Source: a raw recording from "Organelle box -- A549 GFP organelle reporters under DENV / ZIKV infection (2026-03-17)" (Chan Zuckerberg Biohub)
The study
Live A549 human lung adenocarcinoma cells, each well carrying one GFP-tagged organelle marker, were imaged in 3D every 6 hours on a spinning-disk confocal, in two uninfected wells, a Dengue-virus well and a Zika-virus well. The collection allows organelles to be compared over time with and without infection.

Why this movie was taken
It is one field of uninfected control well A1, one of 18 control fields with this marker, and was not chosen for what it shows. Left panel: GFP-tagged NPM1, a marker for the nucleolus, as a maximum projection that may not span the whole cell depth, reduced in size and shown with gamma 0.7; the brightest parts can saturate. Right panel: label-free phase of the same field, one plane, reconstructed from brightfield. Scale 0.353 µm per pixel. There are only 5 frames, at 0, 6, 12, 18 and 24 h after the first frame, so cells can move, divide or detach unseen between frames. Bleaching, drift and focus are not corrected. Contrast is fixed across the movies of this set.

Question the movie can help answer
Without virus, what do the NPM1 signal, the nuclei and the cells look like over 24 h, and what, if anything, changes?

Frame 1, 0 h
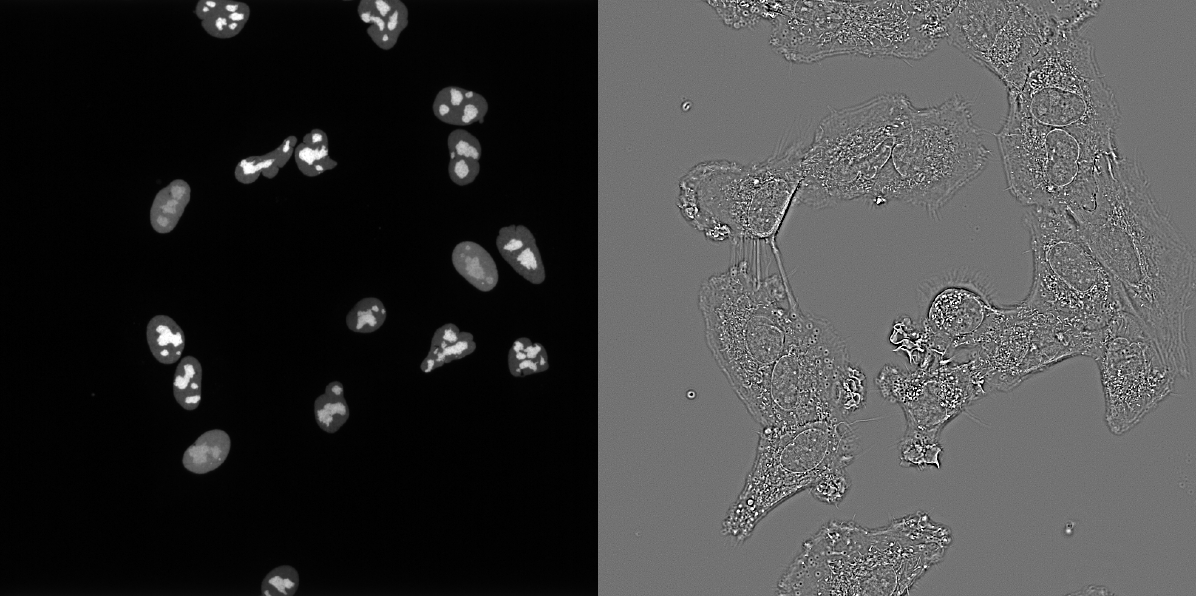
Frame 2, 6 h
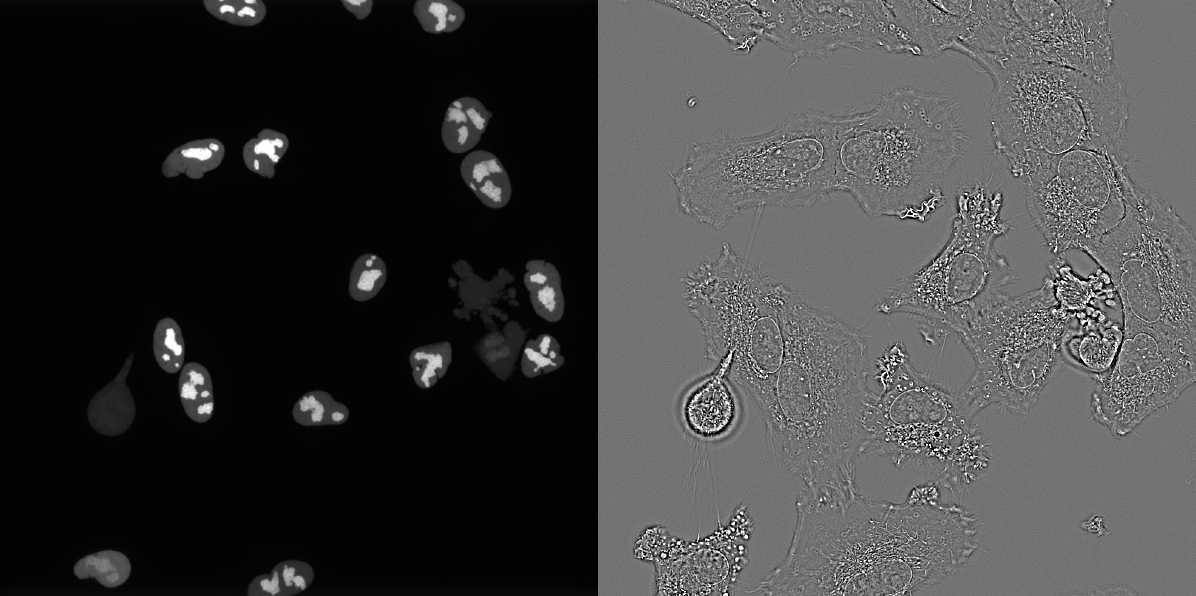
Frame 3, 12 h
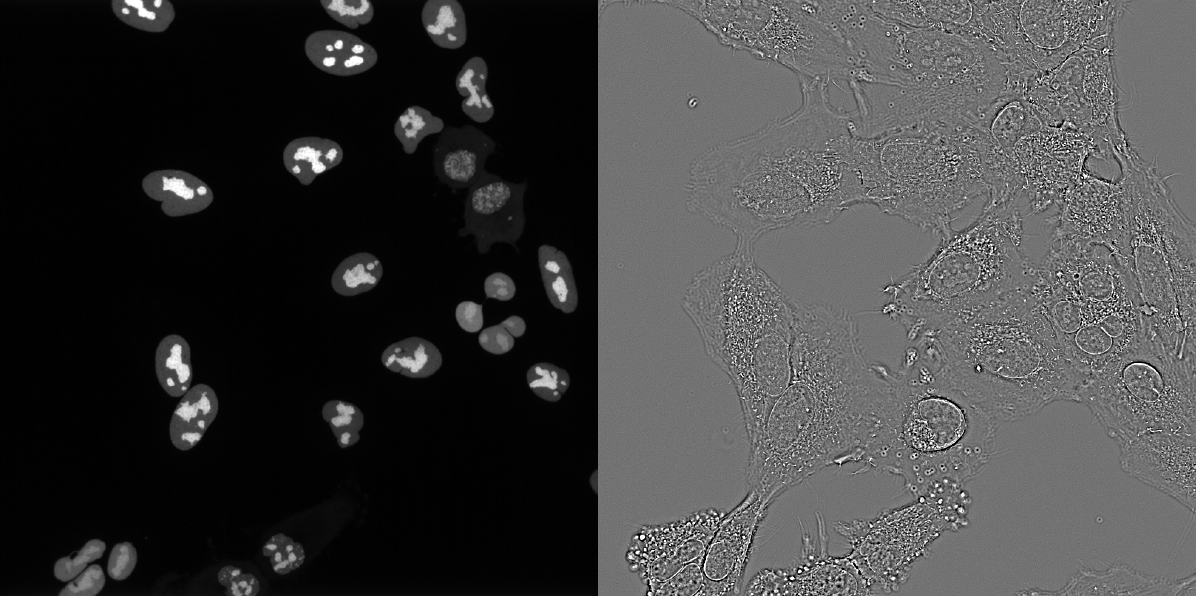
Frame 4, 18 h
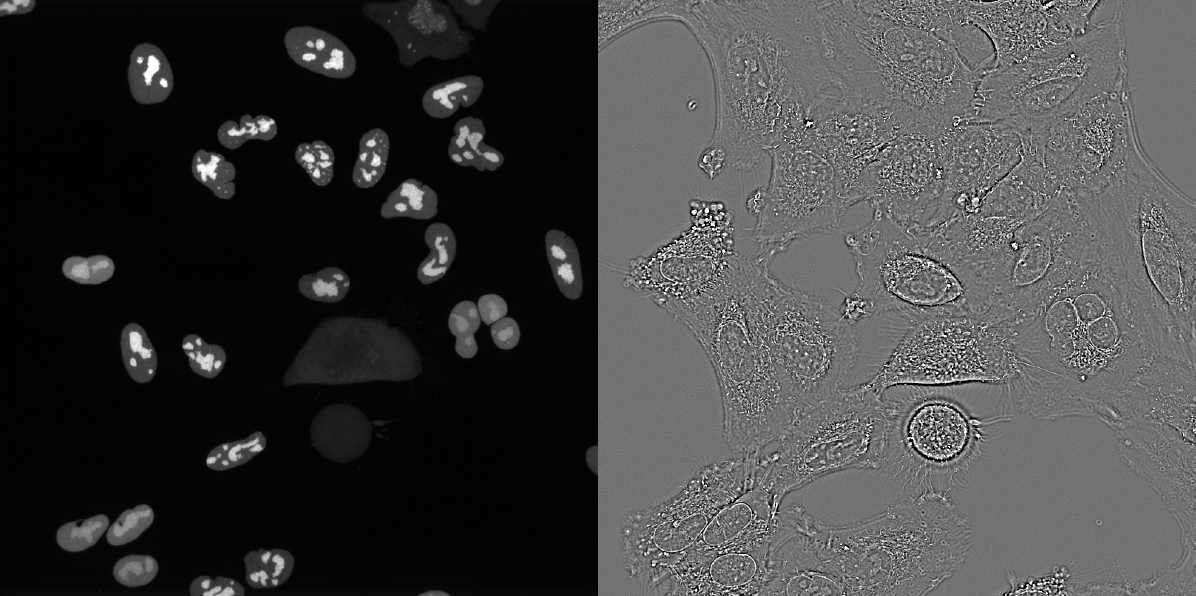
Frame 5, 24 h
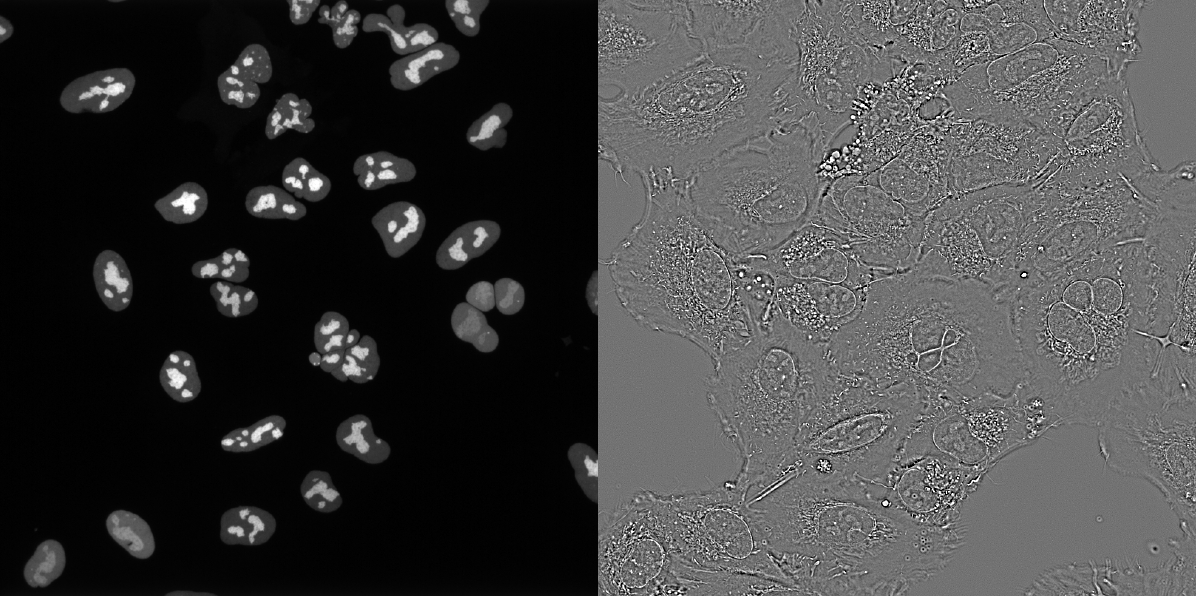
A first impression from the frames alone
A weak NPM1-partitioning state that may survive mitosis and pass to daughters. Seen: three nuclei with faint nucleoli and bright nucleoplasm at 0 h. At 6 h one remains, and two to three cells have NPM1 dispersed: a tailed sphere, and a blebbing body with a faint angular neighbour. By 12 h pale nuclei have reappeared in the right chain where the blebbing body lay, and at the lower left beyond the tailed cell. Pale groups persist to 24 h among bright-nucleolus neighbours, with few clear intermediates. Established: NPM1 leaves the nucleolus at mitosis and normally re-partitions in G1, so a transient stress or cell-cycle stage would be expected to fade or vary. Inference: a stable cell-intrinsic state is reset identically after mitosis. Candidates are a subclone with a different tagged allele or isoform that binds the nucleolus weakly, a different tagged-to-untagged NPM1 ratio, or heritably low rRNA synthesis. The links across 6 h gaps are guesses.

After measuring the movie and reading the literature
Pale-nucleolus cells may breed true
In a cell line carrying a glowing nucleolus marker, a minority of cells hold the marker only weakly in their nucleoli for many hours, and in the few divisions that could be pieced together (two of two outside the main movie) both daughters were weak too, though the cause was not tested and may simply be a genetic variant in the engineered line.

What could not be tested comes first. No division was seen directly, no census of daughters of normal mothers was possible, and the cause is untested. A sister-pair test was run, but inspection showed it was contaminated by newborn and multinucleate cells, so its p value is not used.

NPM1 normally concentrates in the nucleolus. In this uninfected A549 field three nuclei at 0 h have faint nucleoli on a brighter nucleoplasm: ratio about 2, against 4.8-6.8 in the other 14. Across six movies the ratio is bimodal, 65 low, 13 between and 277 high nucleus-frames. Pale nuclei have about 40% more nucleoplasmic and half the nucleolar signal, with the same nucleolar area fraction. They occur in all four wells, rarely in B1.

Could the data handling make this? The maximum projection and unknown black point affect absolute ratios, and saturation compresses the bright class, but pale and bright nuclei sit sharp side by side in one frame, and nucleoplasm rises while nucleolus falls, which focus, bleaching or projection would not give. The 6 h excerpting is the real weakness: it hides divisions. Early-G1 and prophase nuclei also score low briefly.

The state lasts: 13 pale-to-pale links (about 9 cells) against two pale-to-normal and one normal-to-pale, one of these three a proven mislink and two unresolved.

Is it inherited? In the main movie the right-hand pale cell is the only one missing at 6 h, and pale nuclei return at 12 h, but in one multinucleate cell, so this is a failed division. The lower-left group fits one division tentatively. Elsewhere 2 of 2 divisions picked by eye gave pale pairs. In DENV_2 a large pale nucleus is replaced by two half-sized ones, pale to 24 h. In ZIKV_3 two pale sisters are still joined by a bridge at 6 h and pale at 12 h; their mother is probably the pale cell, but a bright neighbour is not excluded. One adjacent pale/normal pair in DENV_2 may be discordant sisters. I put inheritance at 75%.

A reporter variant in a non-clonal line is the likeliest cause (60%, inferred). Weakly retained NPM1 forms are known: NPM1c's defective nucleolar signal in PMC5838202, and B23.3 in PMC3902904 (abstract). Stress redistribution (PMC5133708) is fast and reversible. What remains new is only the persistent minority in this population, which should be allowed for when scoring NPM1 loss in the infected wells. Sequencing and endogenous NPM1 staining of sorted pale cells would decide.

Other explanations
1. Endogenous heritable nucleolar state (rRNA synthesis, NPM1 modification, partners). For: apparent inheritance. Against: nucleolar area fraction unchanged, weak evidence. No test separates it from a reporter variant. About 15%.

2. Nucleolar stress moving NPM1 out. For: known response (PMC5133708). Against: pale cells sit among normal neighbours, stay pale 12-24 h and divide (2 events plus 1 failed). About 10%.

3. Cell-cycle stage. Early G1 and prophase do give low ratios, so this explains part of any uncorrected count. Against it as the whole cause: pale without cytoplasmic signal spans areas 400-2600 and lasts several frames. About 8%.

4. Projection, focus, bleaching, saturation. About 2%, see report.

5. Multinucleation or abnormal division. The main right cluster is multinucleate, but pale single nuclei exist before it, and many multilobed nuclei are bright. About 3%.

6. Virus. Not required: present in wells A1 and B1. Whether virus changes the frequency was not tested (one field each).

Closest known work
Nearest opened: PMC5838202 (passages). Same: NPM1 exists in nucleoplasmic and nucleolar forms, and altered forms differ (LG does not oligomerise; NPM1c has a defective nucleolar signal). Differs: HeLa, 293T and leukaemia biochemistry, no cell-to-cell classes or lineage.

PMC5133708 (opened, passages). Same: EGFP-NPM1 shifts from nucleolus to nucleoplasm. Differs: minutes after added oxidant, reversible by DTT, not inherited.

PMC3902904 (abstract only). Same: isoform B23.3 is retained less in nucleoli than B23.1. Differs: isoforms studied on purpose.

PMC10496494 (abstract only): mutant DDX24 alters NPM1 phase behaviour; different model.

PMC6418128 (abstract only): sister-correlated transcription in mouse ES cells; not localisation.

PMC11037917 (abstract only): split-mNeonGreen tagging; background only.

Left as new: a discrete, persistent, probably inherited weak-retention class inside this A549 NPM1 reporter population.

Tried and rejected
- Over-split segmentation: false low ratios; replaced in a check.
- Phase-panel drift registration: implausible shifts; nuclear positions used.
- Fisher test on links: not used, links repeat about 9 cells.
- Sister-pair test: 1 mixed pair of 48 against 14 expected, but 7 of 19 pale pairs have cytoplasmic glow or are nucleolar fragments of one bright double nucleus, and others repeat the same cells or belong to multinucleate cells. p value not used; no valid sister census was achieved.
- Spatial clustering: pale nearest neighbour 52% vs 21.5%, but 23% vs 17% (p=0.135) after merging same-state nuclei within 55 px. Clonal patches beyond adjacent nuclei are not shown.
- Constant partition coefficient in pale nuclei (log slope 0.99 vs 0.29): forced partly by defining pale with a ratio limit; not used.
- The right cluster as separate daughters: rejected, one multinucleate cell.

